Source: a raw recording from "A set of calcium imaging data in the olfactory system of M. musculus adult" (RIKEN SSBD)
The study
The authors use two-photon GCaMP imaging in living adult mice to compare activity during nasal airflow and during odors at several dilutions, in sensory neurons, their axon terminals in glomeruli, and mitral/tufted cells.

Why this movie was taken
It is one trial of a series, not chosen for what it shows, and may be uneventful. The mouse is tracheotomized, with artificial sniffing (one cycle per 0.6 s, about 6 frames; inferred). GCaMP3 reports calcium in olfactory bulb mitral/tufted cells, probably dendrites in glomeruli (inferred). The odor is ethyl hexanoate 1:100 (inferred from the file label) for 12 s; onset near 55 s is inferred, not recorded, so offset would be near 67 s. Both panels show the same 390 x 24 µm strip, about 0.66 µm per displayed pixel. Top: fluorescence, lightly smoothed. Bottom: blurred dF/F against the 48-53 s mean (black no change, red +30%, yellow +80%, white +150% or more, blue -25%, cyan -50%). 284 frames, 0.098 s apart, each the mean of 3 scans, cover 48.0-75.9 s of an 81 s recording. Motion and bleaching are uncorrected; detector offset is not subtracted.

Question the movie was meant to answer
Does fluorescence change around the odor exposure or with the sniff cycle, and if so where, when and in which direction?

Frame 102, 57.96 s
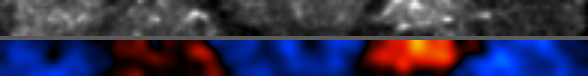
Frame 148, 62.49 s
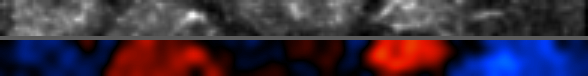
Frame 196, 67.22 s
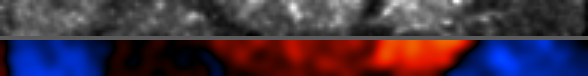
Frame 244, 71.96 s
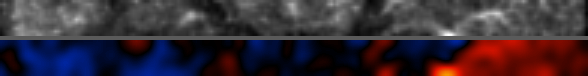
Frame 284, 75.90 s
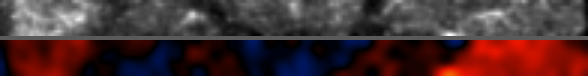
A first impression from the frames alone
Suppression is deepest after the odor ends, following recovery during the odor. Seen: three excited sniffs are followed by suppression, then recovery to swings around baseline from about 63 s. As the odor-driven glomerulus shuts off, this territory falls to about 25% below baseline at 68.4 s, deeper than during the odor and almost without ripple. It recovers by about 72 s and ends above baseline. Inhibition that simply follows odor drive should relax at offset, so this looks like a separate off-inhibition or a loss of sensory input after the odor. Meanwhile the far end rises, so offset pushes two territories in opposite directions.

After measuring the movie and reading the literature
One bulb territory dips deepest after odor ends
When a 12-second odor ends, one patch of mouse olfactory bulb falls to its lowest calcium level and follows the sniffs only weakly for a few seconds, while a patch further along keeps its full sniff rhythm; this happened in all four trials of this field.

In 4 of 4 trials of one field, the bright left territory reaches its lowest level after the odor ends. It fires through about three sniffs of ethyl hexanoate, falls below baseline, climbs back towards it late in the odor, then falls again. One-cycle minima after odor are -38.7, -38.1, -38.7 and -27.8%, against -24.0, -19.6, -25.5 and -12.8% during odor, whichever baseline is used. The colour panel gives a shallower dip (-22%) with the same order and timing, so depth is uncertain but ranking is not.

The sniff rhythm weakens with it. Just after offset the territory's ripple, relative to its own level, is 28-55% of its pre-odor size, below every pre-odor window in 4 of 4, while the third territory is at 109-159% of its own. The sniffing device therefore had not stopped. The ripple does not vanish, and the far territory is also weak in trial 20, so I do not claim complete or unique loss.

The cause is untested. It would need sensory-terminal imaging at offset, blank-valve trials and an airflow record, and none exists here. My idea is that an adapted channel, held up late in the odor by the odor itself, answers clean airflow poorly until it recovers. In its favour, level and rhythm go and return together, and the floor resembles the far territory's floor during odor. Against it, a fair comparison shows the fall is as fast as or faster than ordinary sniff falls (0.3 s fall -24 to -30% against -13 to -24%), which withdraws an argument I first made from a check. Added inhibition is not excluded. I put lost drive at about 45% and bulbar off-inhibition at about 42%. Ongoing inhibition from the odor glomerulus is disfavoured, because it is below +10% by 67.4-68.0 s, while this territory returns to zero only at 71.7-73.6 s.

One part of the first reading fails. The far end does not rise as this end falls; it is still at -33 to -37% in the first second after offset in 4 of 4, then rebounds. Both ends are low together and recover at different speeds.

Averaging, smoothing, motion and clipping do not explain a reversible dip confined to some territories. The strip is thin and the excerpt stops at 75.9 s.

The nearest paper opened, PMC13066794, already shows post-odor suppression and rebound in mouse mitral/tufted glomeruli. What may be new is the deeper second dip after recovery and the weakened sniff locking in one territory. The likely source paper could not be opened and may plot both.

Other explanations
1. Separate bulbar off-inhibition (local interneurons or cortical feedback), about 42%. For: the fast fall, and PMC13066794 favours circuit causes for OFF responses. Against: no positive sign of it. Ongoing inhibition driven directly by the odor glomerulus T4 is disfavoured, as T4 is below +10% by 67.4-68.0 s while T1 is not back to zero until 71.7-73.6 s; long-lasting inhibition set off by T4 is not excluded. T3 rises after offset in 4 of 4 and could be a source; untested.

2. Valve or flow step at offset, about 6%. No flow record or blank trial. T3 ripple exceeds its pre-odor size in 4 of 4, so a flow change is possible; it would have to weaken T1 and spare T3.

3. Residual odor inhibiting T1's receptors, about 4%. Untested.

4. Sniff stopped or generally weakened, under 2%: T3 ripple persists in 4 of 4.

5. Motion, focus, bleaching or display artefact, about 1-2%. Territory-specific, reversible, in both panels, no pixels at black in T1.

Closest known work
Nearest: PMC13066794 (opened). M/T dendritic glomeruli in mice, 5 s odors; OFF responses anticorrelated with ON responses, with ON glomeruli suppressed after odor and others activated. Same: post-odor suppression after onset excitation (T1) and post-odor rebound after suppression (T5). Left as new, in the passages read: recovery towards baseline during the odor and then a deeper dip at offset, and weakened sniff locking in one territory while another keeps it.

PMC8059884 (opened): M/T suppression nearly always accompanied by a fall in glutamate signal. Compatible with lost drive; suppression scored only to 0.5 s after offset.

PMC4585128 (opened): 30 s odor reduces later odor responses through peripheral adaptation, recovering over minutes. Similar idea; slower, and not clean-air drive.

PMC7335155 (opened): OSN antagonism; nothing on post-offset sniff locking in the passages read.

PMC3578271 (not opened, abstract): juxtaglomerular cells signal odor offset.

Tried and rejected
Against my own reading:
- Fall no steeper than sniff falls: first version compared unequal time spans and left out the start of the last fall. The fair version does not support it; withdrawn.
- Ripple abolished: not supported; 28-55% of baseline relative amplitude remains.
- Ripple loss unique to T1: not clean. T5 is also weak in the dip, 0.72-0.88 of baseline in three trials and 0.44 in trial 20. T2 is 0.80-0.84 in two trials and 1.30-1.31 in two. T4 has little ripple before odor and cannot be scored.
- Ripple phase as a sign of odor drive: no clear change in T1. T5's phase did shift during odor in most windows, so the measure can detect a shift.
- Dip depth against T4 late activity: 78, 54, 83, 68% with T1 minima -39, -38, -39, -28%; four trials, no relation claimed.
- Simultaneous opposite push on the two ends: not upheld.

Artefacts: no duplicated frames in the main movie. Motion up to about 0.5 native pixel in trial 19 and 0.8 in trial 16, persisting after recovery. Averaging three scans and smoothing act alike on T1 and T3, and 0.098 s frames sample a 0.6 s cycle about six times, so neither makes a T1-only dip. The excerpt stops at 75.9 s, so the later course is unknown. A thin strip in one plane cannot exclude a contribution from out-of-plane tissue. Display scaling alters depth. One literature search was refused.

